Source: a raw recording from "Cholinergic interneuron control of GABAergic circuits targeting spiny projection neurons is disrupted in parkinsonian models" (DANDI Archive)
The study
The authors ask how striatal cholinergic interneurons control GABAergic circuits that target spiny projection neurons, and compare healthy mice with Parkinson's disease models, using brain slices and simulations.

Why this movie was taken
It is one of many repeated trials, collected to measure electrically evoked acetylcholine release in control and model mice; it was not picked for what it shows. This is a control male C57BL/6 mouse (mouse 1, slice 2, field 3, trial 1), 280 µm sagittal slice, striatum. Two-photon imaging (920 nm) of GRAB-ACh3.0, a membrane sensor that brightens when it binds extracellular acetylcholine. Left: fluorescence, fixed contrast. Right: dF/F against the 3 s before the pulse, -20% (black) to +150% (white), more heavily smoothed. The field is a disc 50 µm across (0.13 µm per pixel); the corners and central dot are unscanned. 226 frames, 0 to 11.56 s, about 19.5 per second. One electrical pulse is logged at 4.95 s, from a bipolar electrode outside the field. Frames are smoothed over three in time; fine flicker is photon noise; motion and bleaching are uncorrected. No structures are labelled.

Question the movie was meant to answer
Does sensor fluorescence change around a single electrical pulse in control striatum, and if so when, where and for how long?

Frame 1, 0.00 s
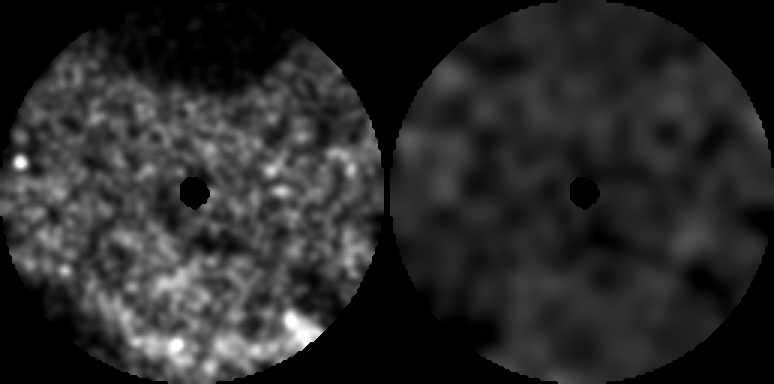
The striatal neuropil is at rest, with no release event standing out. Cholinergic interneurons make up only about 1% of striatal neurons, but their highly branched, varicosity-rich axons fill the tissue (PMC9513193). In other slice work, these cells fire spontaneously at about 3-10 per second (PMC8878708) and supply a low acetylcholine tone, which acetylcholinesterase clears quickly. Acetylcholine acts on nicotinic receptors, including those on GABAergic interneurons and dopamine axons, and on muscarinic receptors of spiny projection neurons and of the cholinergic cells themselves, so it can steer inhibition of the projection neurons.

The sensor, a modified M3 muscarinic receptor carrying a fluorescent protein, sits in cell membranes and reports the acetylcholine outside them. Here it labels a fine, dense mesh, probably intermingled dendrites, axons and other thin processes. The unlabelled area at one edge has a smooth border that would complete a circle about 29 µm across. That is large for a striatal cell body, even a cholinergic one at 15-25 µm (PMC8878708), so a myelinated fibre bundle or a vessel is likelier. The brightest patches probably reflect dense sensor membrane rather than local release.

dF/F averages about 5% above zero, with mottling expected from photon noise. Other control recordings also start about 4-8% high, so sensor that has not yet bleached explains this better than extra acetylcholine. The coming pulse should depolarise local axons, testing how much acetylcholine they release, how widely it spreads and how long it lasts.

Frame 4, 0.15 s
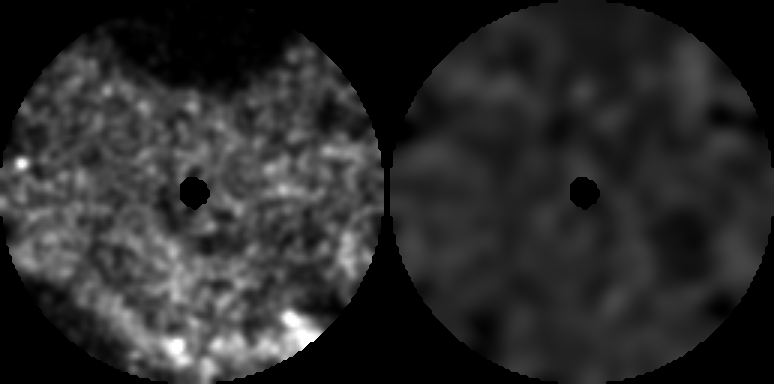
The striatal neuropil stays at rest, and its extracellular acetylcholine shows no detectable change over this 0.15 s. Faint lighter and darker patches in dF/F shift position or fade within a few frames without building or spreading, and the average over the neuropil moves by only about 1%, no more than its frame-to-frame scatter. Acetylcholine release large enough to bind much of the sensor should outlast a single frame, because GRAB-ACh3.0 needs hundreds of milliseconds to lose its signal. These patches therefore fit photon noise better than release and clearance.

The whole neuropil sits about 5-6% above the average of the last 3 s before the pulse. Bleaching that is still to come is the likeliest reason, since other control recordings start high too, but a slightly higher acetylcholine tone at the start cannot be excluded. Nor are the cholinergic axons necessarily silent: scattered spontaneous release from a few varicosities, or a steady tone balanced by acetylcholinesterase, could continue below what this brief, noisy stretch can resolve.

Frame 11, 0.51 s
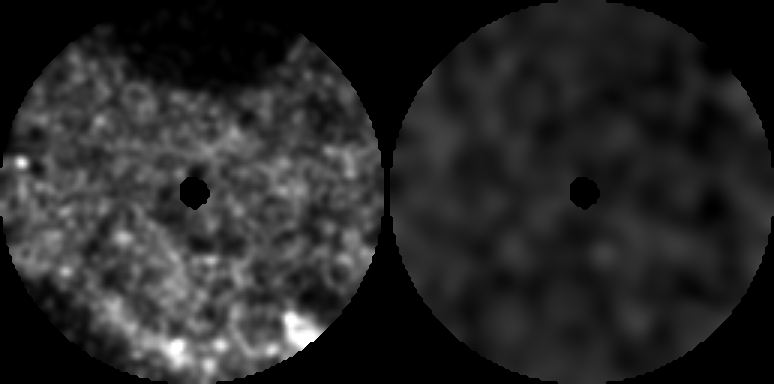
The neuropil remains at rest, with no rise in acetylcholine shared across the field, but its sensor signal slips from about 6% to 2% above the reference level over these 0.36 s. Fresh bleaching as the laser begins to scan is the likeliest cause, because other control recordings start with a similar early decline. A falling acetylcholine tone would look the same, so the slope alone cannot show that release has changed. Small dF/F patches appear and dissolve in different places without growing or spreading.

The absence of a shared rise is still informative about the cholinergic axons. At the 3-10 spikes per second reported in other slices (PMC8878708), any active cells with axons here have probably fired during the half second seen so far. If they did, their release was too sparse, too unsynchronised or too quickly hydrolysed by acetylcholinesterase to lift the whole field. Equally, few of the local axons may have been active. The frames cannot separate these possibilities.

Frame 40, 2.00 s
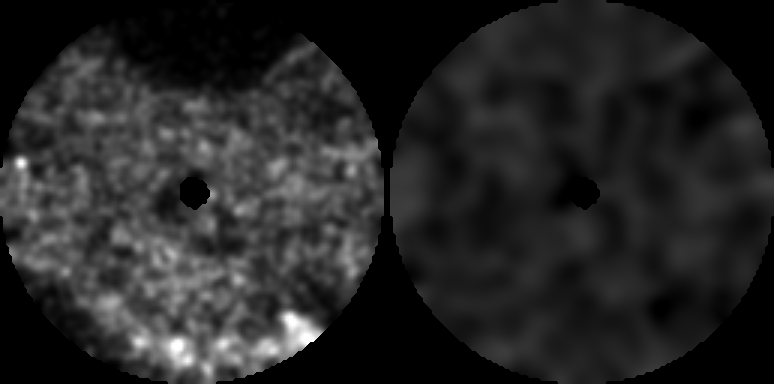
The striatal neuropil stays at rest through 2.00 s, with no acetylcholine rise shared across the field. Its average sensor signal drifts down a further 2% or so to the reference level, ever more slowly. Bleaching that is settling after the start of scanning fits this course better than a steady loss of acetylcholine, though the sensor alone cannot exclude the latter. Local dF/F patches do not persist or spread, so they remain consistent with photon noise. The sensor-rich membranes and the unlabelled area hold their positions, so the tissue is not drifting.

The longer quiet makes a large synchronous release less likely: at the rates reported in other slices, an active cholinergic interneuron would probably have fired many times by now. Any such firing was probably scattered among axons, with release and acetylcholinesterase breakdown roughly in balance, though silent local axons would look the same. From about 1.95 s the dF/F reference window applies, so the average from here to the pulse is zero by definition.

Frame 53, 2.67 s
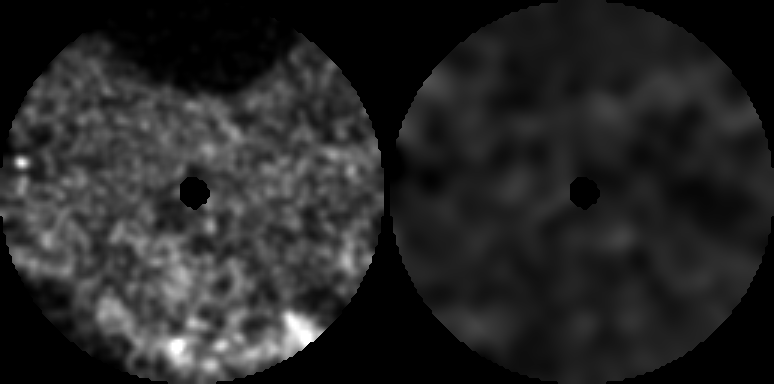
The striatal neuropil remains at rest, with no acetylcholine rise that builds, persists or spreads between 2.00 and 2.67 s. The clearest local candidate, a faint patch of raised dF/F in the neuropil beside the unlabelled area at 2.11 s, has faded by 2.21 s. Sensor that had bound released acetylcholine would probably dim more gradually, so photon noise is the better explanation, although a very small release from a few varicosities cannot be excluded.

This stretch lies within the reference window, but only the average over those 3 s is set to zero, so a brief synchronous release would still stand out. None does. Steady tone is a different matter: acetylcholine continuously released and hydrolysed at matching rates would be absorbed into the baseline, so the flat dF/F cannot show how much is present.

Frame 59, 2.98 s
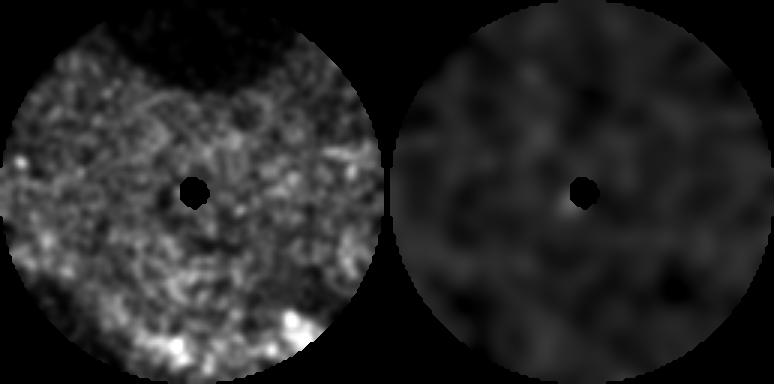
The striatal neuropil is still at rest, with no rise in acetylcholine shared across the field between 2.67 and 2.98 s. One small patch at the edge of the central unscanned spot does lift slightly in dF/F at 2.88 s and lasts through 2.98 s without spreading. Release from one or a few varicosities could look like this, but a single noisy frame would also last three frames after the temporal smoothing, and the sensor there is dim and bordered by unscanned pixels, which exaggerates dF/F noise.

Whether the patch then decays gradually, as acetylcholine-bound sensor would, or vanishes at once would help separate the two. Either way, the surrounding neuropil does not follow, so there is no sign of cholinergic axons firing together here.

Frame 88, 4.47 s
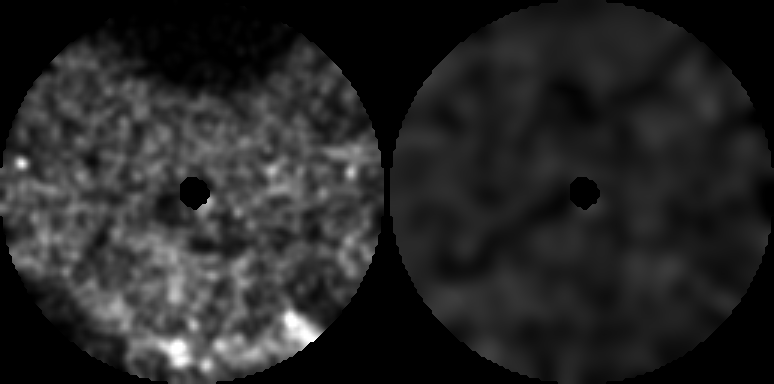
The striatal neuropil reaches the last half second before the pulse still at rest, with no shared rise or fall in acetylcholine between 2.98 and 4.47 s. The small patch beside the unscanned centre is gone by about 3.05 s, dips below baseline and flickers up again at 3.34 s. That erratic course favours noise in dim sensor over release from a few varicosities, which should fade more smoothly and not undershoot. Later light and dark patches, including the dark streak at 4.47 s, appear in different places and do not persist.

The pulse will therefore probably meet axons that have not just released acetylcholine together. This matters because, in other work, M2 and M4 muscarinic receptors on cholinergic interneurons act as inhibitory autoreceptors (PMC11683150), so a recent burst could have weakened the response. Steady autoreceptor inhibition by a constant tone remains possible and would be invisible here.

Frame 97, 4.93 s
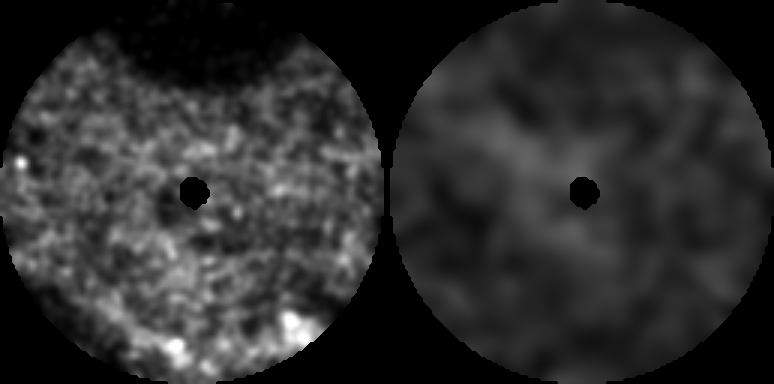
The pulse has reached the cholinergic axons, and acetylcholine begins to rise. The neuropil's average signal stays within about 2% of baseline through 4.88 s, then jumps to about 10% above it at 4.93 s, some ten times its usual scatter. Noise cannot produce so large a shared step.

The label falls just before the logged pulse at 4.95 s, but each frame takes about 50 ms to scan and three-frame smoothing mixes in later signal, so release need not precede stimulation. Depolarised axons would release acetylcholine within milliseconds, before sensor binding becomes visible.

Neuropil around the unscanned centre has already risen by about 24%, whereas neuropil toward the disc edge is up by only about 6%. Three other control recordings show the same centre-first start, so this order probably reflects when the laser passes each place relative to the pulse, not acetylcholine spreading outward. A band running from the centre toward one side is brighter still, at about a third above baseline, which could be a first sign of uneven release.

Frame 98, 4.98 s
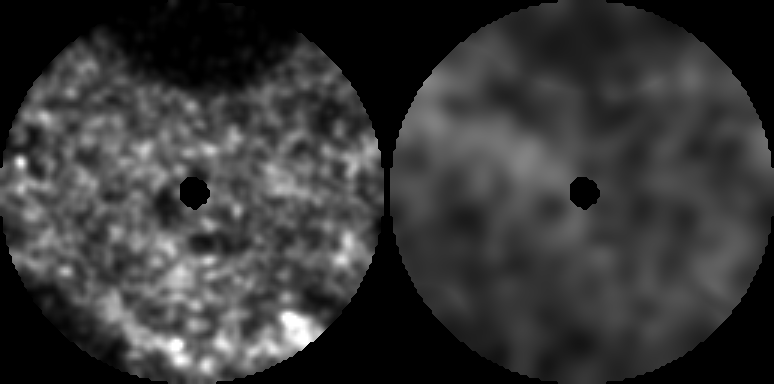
Acetylcholine is now rising across almost the whole neuropil, because the pulse has made many cholinergic varicosities release together. The average signal has reached about 22% above baseline, and nearly all of the sensor-bearing area lies above zero, against about half before the pulse. So broad and abrupt a rise, timed to the pulse, rules out photon noise and makes a chance spontaneous event very unlikely.

Diffusion from one site, limited by acetylcholinesterase, could hardly cover 50 µm in about 50 ms, so release at many sites fits better. The unlabelled area gains only about 5% as much light as the neuropil, so the rise comes from the sensor and not from light added to the whole field.

Release is probably uneven. The band beside the unscanned centre and the neuropil at the disc edge where it ends have risen by about 50-55%, the neuropil away from them by about 19%. Resting sensor there is only slightly dimmer than average, so low baseline brightness does not explain the difference; denser or better recruited cholinergic axons could. Smoothing blurs the onset, so this need not be the peak.

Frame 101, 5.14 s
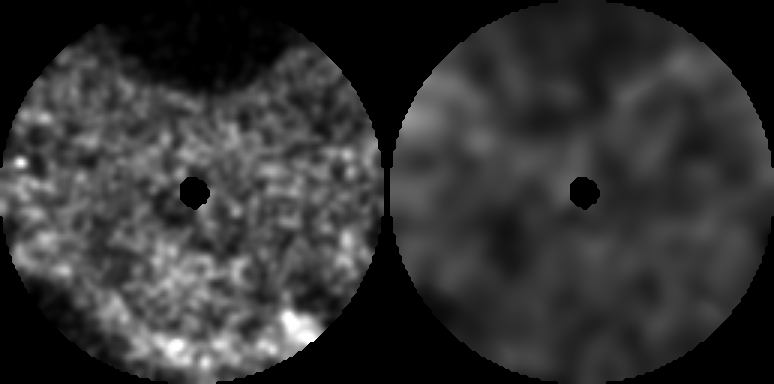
The evoked acetylcholine signal has peaked and is now falling. The neuropil averages about 24% above baseline at 5.04 s, roughly 0.1 s after the pulse, and about 17% at 5.14 s. The pulse probably released its acetylcholine within milliseconds; the sensor then filled, and diffusion and acetylcholinesterase are now lowering the free transmitter.

The size of the response differs across the tissue. At the peak, neuropil at the disc edge rises by about 73% and the band leading to it by about 50%, while the remainder rises by about 20%. By 5.14 s the band has lost half its rise, and the edge patch still holds nearly 60%. These differences exceed the mottling seen before the pulse, so they probably mark places where more cholinergic varicosities released, although one trial cannot show whether they are fixed sites.

The sensor-rich membranes hold their positions, so tissue movement does not explain the change. The simultaneous fall over the field, without a spreading front, fits local clearance around many release sites.

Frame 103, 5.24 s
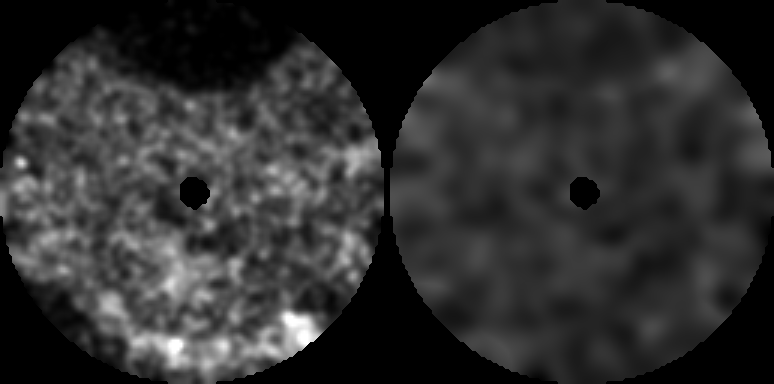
Acetylcholine is being cleared: about 0.3 s after the pulse, the neuropil's average signal has dropped from 17% to 11% above baseline, less than half its peak 0.2 s earlier. The lift is still shared, with over 90% of the sensor-bearing area above zero. The edge patch falls faster than its surroundings, from nearly 60% to about 25%, so the local peaks are levelling out as acetylcholine diffuses away and is hydrolysed.

The sensor's own unbinding must slow what is seen, so receptors near release sites probably experienced a briefer pulse than this. But unbinding is not the only limit: in other striatal slices, partly inhibiting acetylcholinesterase lengthened the GRAB-ACh3.0 signal after a single pulse without changing its peak (PMC13449880). Enzyme breakdown therefore probably helps set the decline seen here too. Weak late release cannot be excluded, but nothing in the steady fall calls for it.

The remaining mottling is nearly as large as the lift itself, so single spots can no longer be assigned to release sites.

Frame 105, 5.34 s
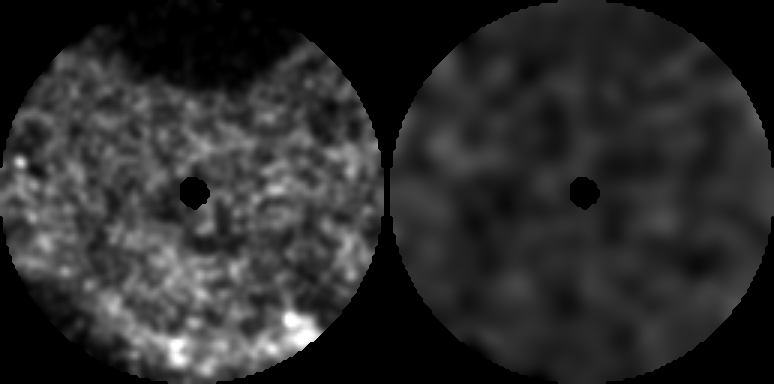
The acetylcholine signal is still decaying about 0.4 s after the pulse and has not yet reached its pre-pulse level. The neuropil averages about 7% above baseline at 5.34 s, down from 11% at 5.24 s, and roughly four fifths of the sensor-bearing area is still raised, although mottling now hides this in most single spots. The light patches at the disc edge have mostly sunk into the surrounding neuropil.

Because the decline is shared rather than spreading outward, bound sensor is probably emptying across the field as acetylcholinesterase keeps free transmitter low, with no sign of a second round of release. Free acetylcholine may have cleared earlier than the sensor shows.

In other work, a pause in cholinergic firing can follow strong activation and lower acetylcholine below tone. A shared dip below the pre-pulse level would be needed to suggest that here, and the average is still above it; the scattered dark spots are not enough.

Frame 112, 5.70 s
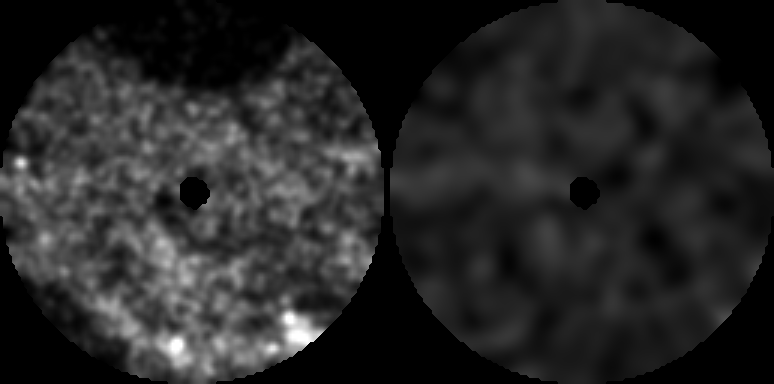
The neuropil's acetylcholine signal completes most of its return, falling from about 7% to under 2% above baseline between 0.4 and 0.75 s after the pulse, with neither a shared second rise nor a dip. From its peak, the fall is close to a single exponential with a time constant of about 0.28 s, and three other control recordings decay at a similar 0.2-0.3 s. The speed is therefore typical of this preparation: acetylcholinesterase and diffusion probably remove the transmitter quickly, and the sensor empties behind them.

A patch in the band between the unscanned centre and the disc edge stays nearly 30% above baseline until 5.34 s and fades by about 5.6 s. It lies where the response was strongest, so it could be a local remnant of release, although noise may exaggerate it. The faint band at 5.70 s is near the mottling level and does not grow.

Downstream effects can outlast the transmitter: M2/M4 autoreceptors activated by the release could still be restraining cholinergic axons, unseen by this sensor.

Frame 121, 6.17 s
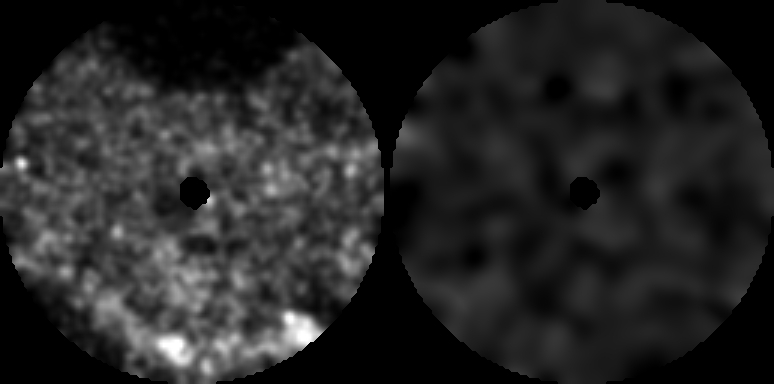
The last of the evoked acetylcholine signal disappears, and the neuropil is back at its pre-pulse level by about 1.1 s after the pulse. The average passes from about 1.4% above the reference at 5.70 s to about 1.2% below it at 6.17 s. Slow bleaching probably accounts for the shift below zero: allowing for it, a tail of about 1% persists to roughly 6.0 s, and no dip follows. A dark spot beside the unscanned centre lasts from 5.86 to 6.01 s and is gone by 6.06 s; the surrounding neuropil does not follow, so noise in dim sensor explains it better than a local loss of tone.

This is a window in which a pause in cholinergic firing, described after strong activation in other work, might lower acetylcholine. The absence of a dip larger than about 1% does not show that the interneurons kept firing: if resting tone occupies little of the sensor, even complete silence would barely dim it. An electrical pulse also excites axons directly, so it may release acetylcholine without driving the cell bodies strongly enough to make them pause.

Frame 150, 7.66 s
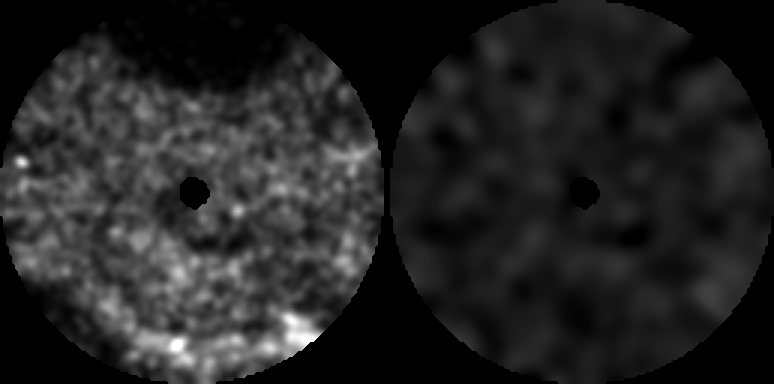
The neuropil stays at its pre-pulse acetylcholine level from about 1.2 to 2.7 s after the pulse, with no late release or lasting dip shared across the field. Its average sensor signal slides from about 1% to about 2% below the reference, a slow decline that continues the bleaching seen before the pulse and appears in other control recordings. Once this is allowed for, the level is flat to within about 1%. Light and dark dF/F patches lie in different places at each moment, as photon noise would produce.

In other work, a pause in cholinergic firing can end in rebound firing. A strong, synchronised rebound should have lifted the whole field and was not seen, so any resumed firing was probably weak or scattered among axons. The sensor-rich membranes hold their positions, so the tissue has not drifted.

The evoked signal was therefore confined to about the first second. Slower muscarinic effects on spiny projection neurons could continue after the transmitter is gone, but this sensor cannot show them.

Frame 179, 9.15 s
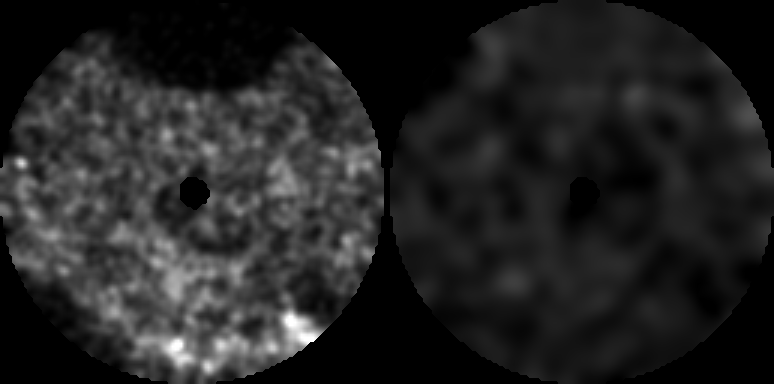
The neuropil stays at its pre-pulse acetylcholine level from about 2.7 to 4.2 s after the pulse, with no shared release or dip beyond the slow bleaching, which has taken the average to about 2-3% below the reference. Light and dark dF/F patches still change place. The darkest ones, beside the unscanned centre at 8.63-9.15 s and at the disc edge next to the unlabelled area at 9.15 s, lie where sensor is dim and dF/F is least reliable, so a local fall in tone is an unlikely cause.

The return to baseline has now lasted longer than the 3 s reference window, so the pulse left no detectable slow shift in the balance between cholinergic release and acetylcholinesterase breakdown. A change in tone smaller than about 1%, or one as slow as the bleaching, could still hide. Nor does a flat signal show that the axons are ready to release fully again: vesicle supply and autoreceptor restraint may recover more slowly than the transmitter clears. Only a second pulse could test that.

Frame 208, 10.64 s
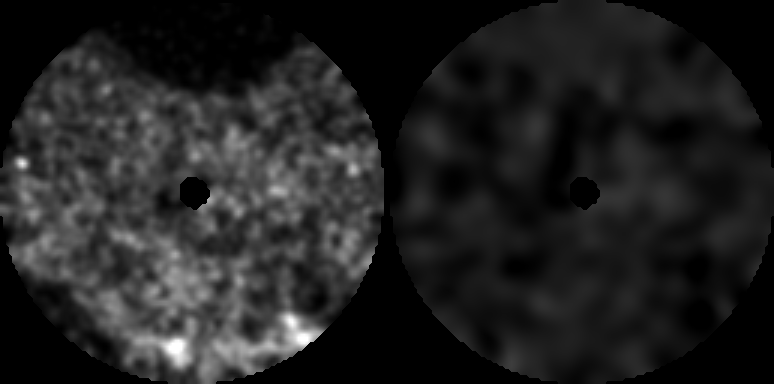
The neuropil stays at its pre-pulse acetylcholine level from about 4.2 to 5.7 s after the pulse, with no shared release or lasting dip. Its average now lies about 3% below the reference, where steady bleaching of roughly 0.4% per second would put it. A brief extra fall to about 5% near 10.6 s is only some 2% below that trend and within the range of the scatter, so it is not evidence of lower tone. A dark wedge in dF/F at 10.12 s is gone by 10.38 s, and a dark streak beside the unscanned centre is brief as well. A dark spot next to that centre comes and goes, as expected where little sensor gives few photons.

This long quiet frames the earlier response. Outside it, the neuropil average never leaves its bleaching trend by more than about 3%, whereas the pulse raised it by about 24%. Chance is therefore not a plausible explanation. Cholinergic axons may still be firing, but any release is probably scattered and cleared by acetylcholinesterase without raising the field average detectably.

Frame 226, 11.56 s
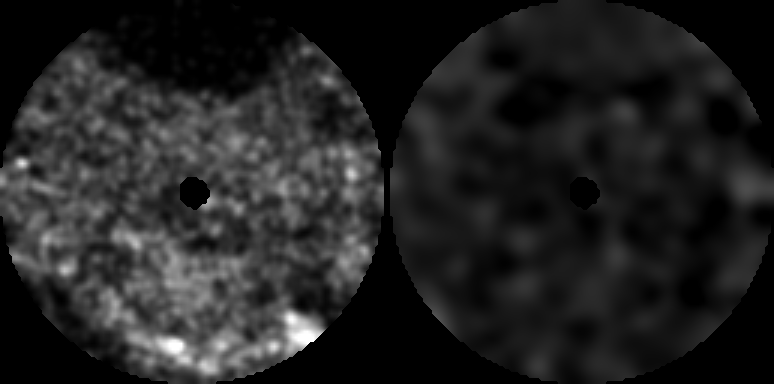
The neuropil ends the recording at its pre-pulse acetylcholine level, with no shared release or lasting dip from about 5.7 to 6.6 s after the pulse; the average, about 3% below the reference, follows the slow bleaching. The patch at the disc edge at 11.56 s is present in the last two frames, as smoothing would make a single noisy frame appear, and the final frame has fewer neighbours to average, so it cannot be read as new release.

Over the whole trial, the clear event is one widespread rise that begins with the pulse, peaks at about 24% near 5.04 s, halves within about 0.2 s and is gone by about 1 s. Many cholinergic varicosities probably released acetylcholine together, more strongly in a band and a patch at the disc edge, and diffusion and acetylcholinesterase then cleared it. In three other control recordings the peak ranges from about 24% to 77%, so this field is at the low end. Fewer recruited axons, greater distance from the electrode, low release probability or autoreceptor restraint could each explain that. Repeated trials would show whether the strong areas are fixed.

